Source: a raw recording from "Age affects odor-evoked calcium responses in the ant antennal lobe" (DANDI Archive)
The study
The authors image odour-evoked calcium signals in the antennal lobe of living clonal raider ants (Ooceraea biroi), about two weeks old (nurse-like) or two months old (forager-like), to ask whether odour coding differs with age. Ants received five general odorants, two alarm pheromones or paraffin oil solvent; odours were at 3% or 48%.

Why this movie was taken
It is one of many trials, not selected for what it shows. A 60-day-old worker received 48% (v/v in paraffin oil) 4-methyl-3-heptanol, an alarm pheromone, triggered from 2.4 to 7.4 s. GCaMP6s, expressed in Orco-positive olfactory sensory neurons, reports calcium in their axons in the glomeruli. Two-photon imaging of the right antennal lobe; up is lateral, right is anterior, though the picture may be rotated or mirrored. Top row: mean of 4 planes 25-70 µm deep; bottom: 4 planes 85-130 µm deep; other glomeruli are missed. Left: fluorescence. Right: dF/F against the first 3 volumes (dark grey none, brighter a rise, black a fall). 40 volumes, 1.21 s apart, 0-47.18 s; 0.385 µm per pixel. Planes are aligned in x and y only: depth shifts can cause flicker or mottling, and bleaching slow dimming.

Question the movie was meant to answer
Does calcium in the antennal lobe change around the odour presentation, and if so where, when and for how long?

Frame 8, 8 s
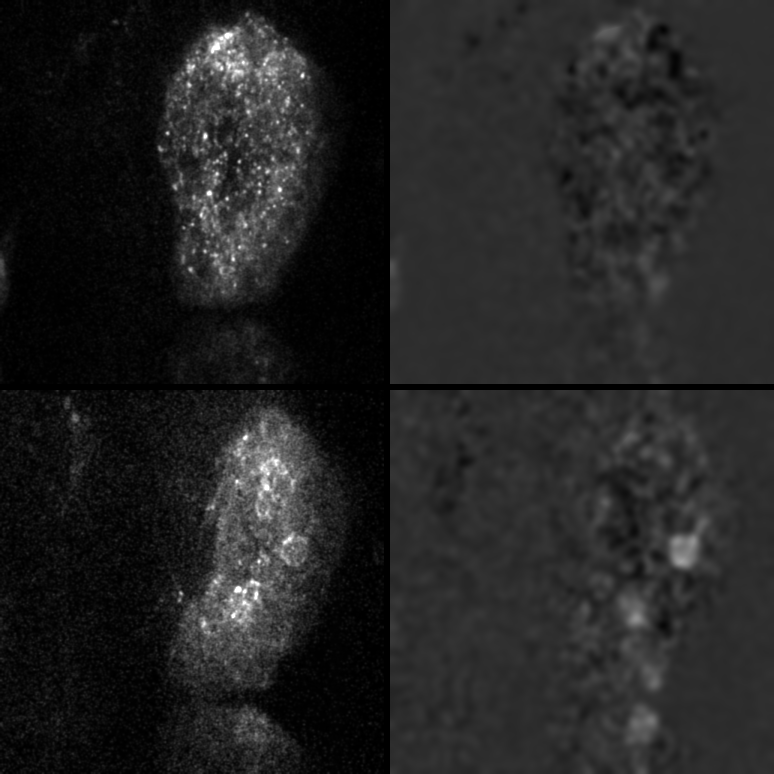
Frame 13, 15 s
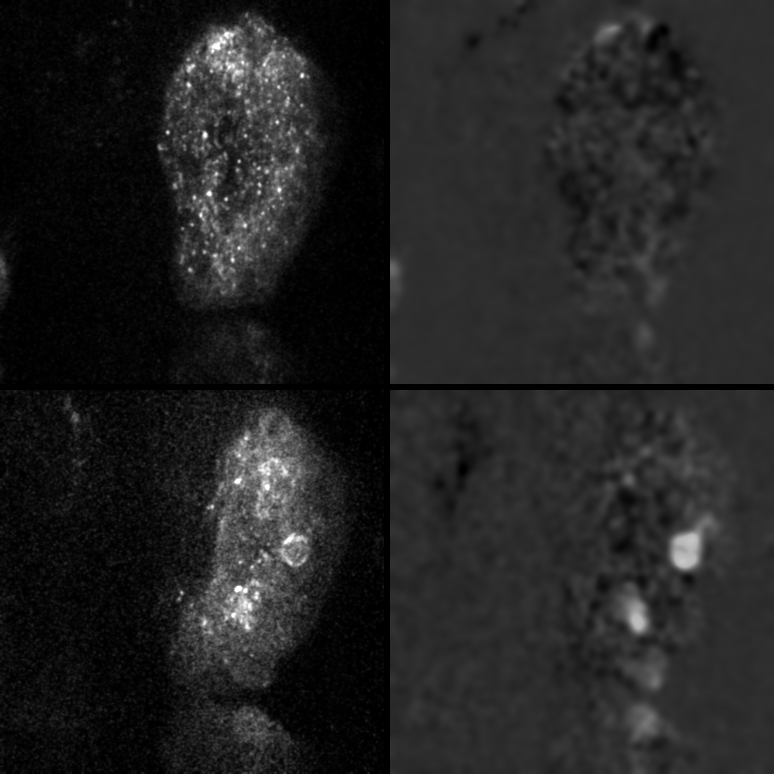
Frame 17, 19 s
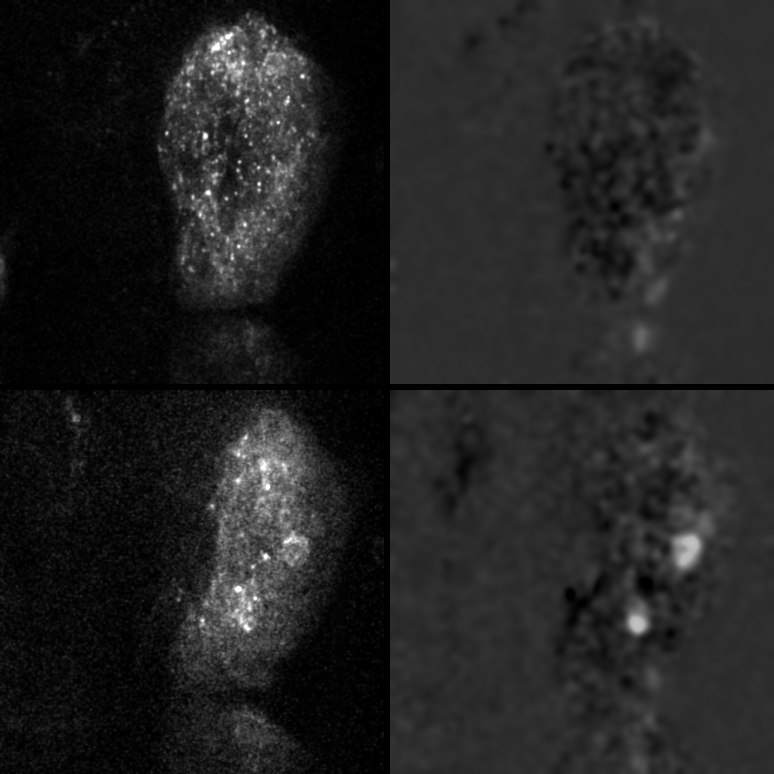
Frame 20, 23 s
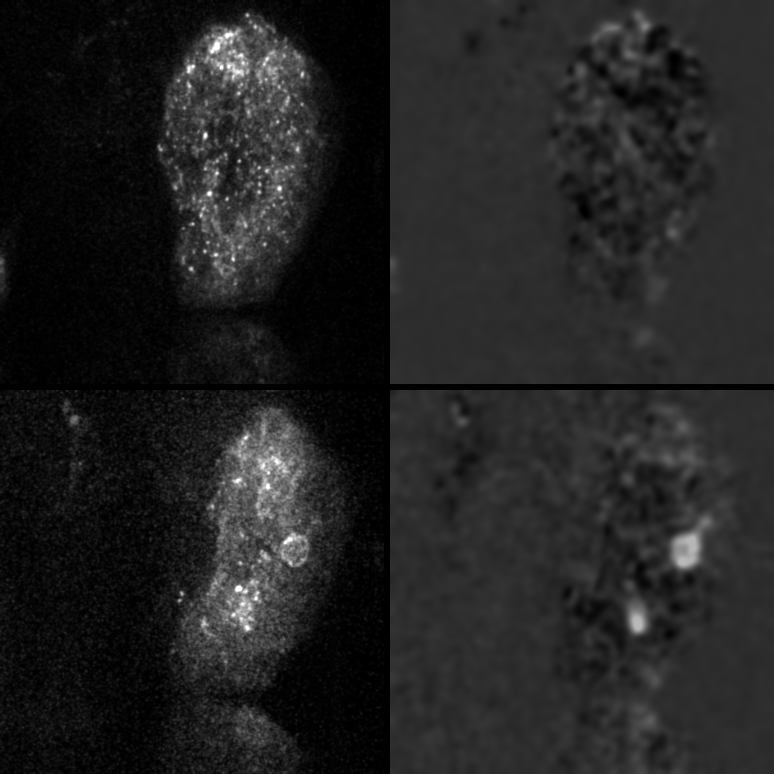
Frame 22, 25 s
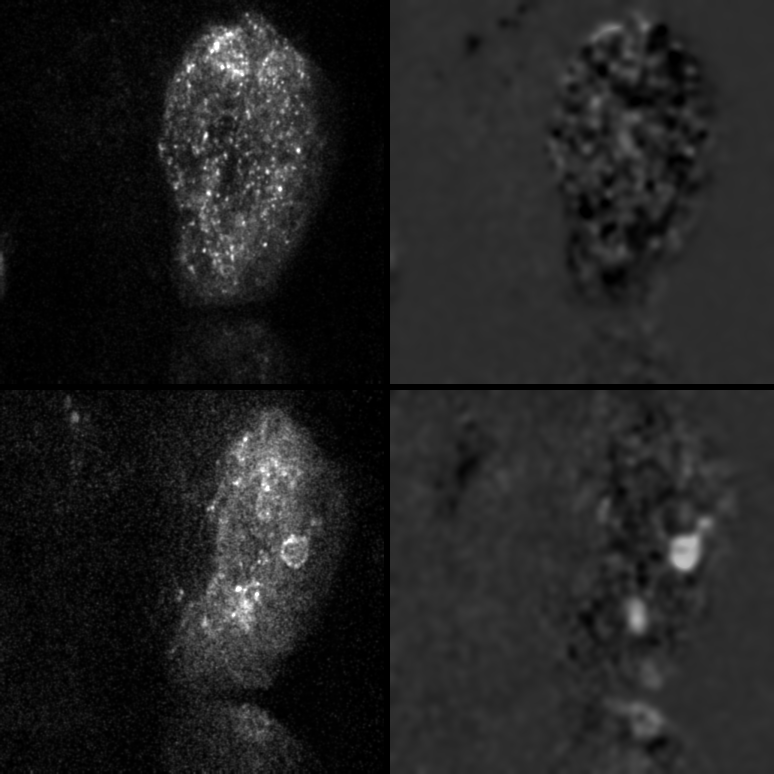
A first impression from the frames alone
Sensory axon calcium outlasts a 5 s alarm pheromone pulse by almost 40 s. Seen: both territories keep brightening after the valve closes at 7.4 s, hold into about 20-23 s, and are still about a third of peak at 47 s. Decline shows in matching tissue views (19, 27 and 42 s), so depth shifts do not create it. Established: GCaMP6s usually decays within seconds, so the indicator alone is too fast. Inference: continued receptor neuron firing, from lingering odour, slow receptor release or poor odour clearance in the sensillum; prolonged calcium in terminals without spikes is also possible. A persistent alarm input could keep the ant aroused after the source has gone.

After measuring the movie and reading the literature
Ant smell signal outlasts a short alarm puff
After a 5-second puff of alarm pheromone, calcium in a few smell-neuron terminals of older clonal raider ants usually keeps rising after the puff and is still raised about 40 seconds later, but vapour lingering in the set-up was not measured and may explain it.

A five-second puff of an ant alarm pheromone leaves calcium raised in a few glomeruli for most of a minute. Across four such trials in three old ants, 14 of 15 responding deep territories were still above noise at 42-47 s, and 13 of 15 had gone on rising after the valve closed. In the main movie the anterior glomerulus and the mid-lobe core climb until about 20 s, decay with time constants of 30±2 and 25±3 s, and hold 0.41 and 0.33 dF/F at 42-48 s, about half of their plateau. Frames matched to the baseline tissue pattern agree, though only one falls late.

The cause is untested. No vapour trace, spike recording, solvent trial or lower pheromone dose was available.

Some results go against a simple reading. In the same ant's repeat, circles on these two territories respond weakly and hold nothing late (0.02, -0.02); only one edge of the anterior glomerulus passes, marginally, and not without ring correction. Brightness and shape of that glomerulus differ there, and 2.3% of its pixels are saturated, so depth or display may be involved. Two other territories do keep a tail. With 48% isopropanol in this ant, 0 of 2 responding areas, which lie left of the lobe, keep one; with 3% isopropanol in a young ant, 4 of 9 do. These comparisons differ in odour, dose, age or tissue, so they settle neither specificity nor mechanism. Territories were chosen by their response at 8.5-19 s, which favours late ones.

The images average four planes and are aligned only sideways, so signals from different depths can mix. That could distort weak regions but is unlikely to create compact tails, 14 of 15 of which survive without local correction.

Lingering odour is my leading explanation, at about 55%. The authors themselves treat frames 1-5 as before the usual response and take the peak from frames 9-14, after the nominal closing, so late peaks are ordinary in this set-up. Vials, a valve delay and parafilm at the antennae could each prolong exposure. Slow receptor termination is the main rival: some fly neurons fire for minutes after half a second of odour. Glomeruli with different decay in one ant fit this, but also fit different affinities under a fading vapour.

The nearest paper is the source itself: its captions indicate that these time courses are plotted and its area measure runs to frame 40, while the text I read remarks on slow decline only for 3-hexanone. The 2023 companion was unavailable. What is left as new is a count of the tail, not a mechanism. Ordinary and repeatable; low interest.

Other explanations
1. Slow receptor termination: neurons keep firing after the odour has gone (about 27%). For: fly precedent lasting minutes (PMC4735300); in one ant ROI 2 holds 0.71 at 42-48 s while ROI 1 falls from 0.59 to 0.24. Against: no vapour or spike data.
2. Prolonged terminal calcium without spikes, or slow extrusion and indicator buffering (about 13%). For: slow indicator, large signals. Against: the rise after the pulse; faster return with isopropanol in the same ant.
3. Depth drift, bleaching, projection or ring correction (about 3% for the main result). Each deep image is a mean of 4 planes, aligned only in x and y, so signals can mix across depth and weak ROIs can be distorted. Against: depth-matched frames agree, 200 random circles set the noise, and 14 of 15 tails survive without ring correction. This rival is much stronger for A's edge in the repeat (uncorrected -0.03) and for the young-ant isopropanol trial, where responses are broad and a ring is not neutral.
4. Carry-over between trials (about 2%). A is brighter against its surround at baseline in the other same-ant trials (1.85 and 2.32 against 1.23), but it is flat for 47 s with isopropanol, more like a different imaged depth.

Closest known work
Nearest: PMC11265976 (opened). Same recordings and odour; late peak window and time series out to frame 40. Left as new: only an explicit measure of the tail per territory and its count across 4 trials.
PMC4735300 (passages opened): 0.5 s of methyl 2-propenoate leaves fly ab1A neurons firing for minutes, receptor-specific. Same: output far outlasting a pulse. Differs: fly, spikes, ordinary odorants.
PMC5960692 (passages opened): prolonged calcium in fly receptor-neuron axons after 10 s odours with PID-checked near-square pulses; most glomeruli return to baseline within the 20 s recording. Same: axonal calcium. Differs: shorter tails, verified delivery.
PMC9941220 (passages opened): behaviour to these pheromones with the source left in place; no calcium imaging.
Hart et al. 2023 (tried as PMC10334690): not in the open collection; unchecked, and the likeliest place for earlier traces.
PMC13733831 (2,027 characters available): no match for decay or duration terms.

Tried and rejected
Depth shift as the cause of the main tails: not supported. Repeated frames and widespread saturation: rejected (0.46% of pixels in A, 2.3-4.7% in A in the other same-ant trials, a check, which can blunt its response there). Specificity to alarm pheromone: undecided; 14 of 15 against 0 of 2 and 4 of 9 territories with isopropanol, but ant, age, dose and tissue differ. My earlier statement that 3% isopropanol repeats the tail was based on two hand-picked ROIs (0.44 and 0.29); automatic detection gives 4 of 9, so I narrow it. A's tail does not clearly repeat in the same ant. Carry-over in A: not supported. Territories were detected from the response itself at 8.5-19 s, which favours late responders and may inflate the counts.

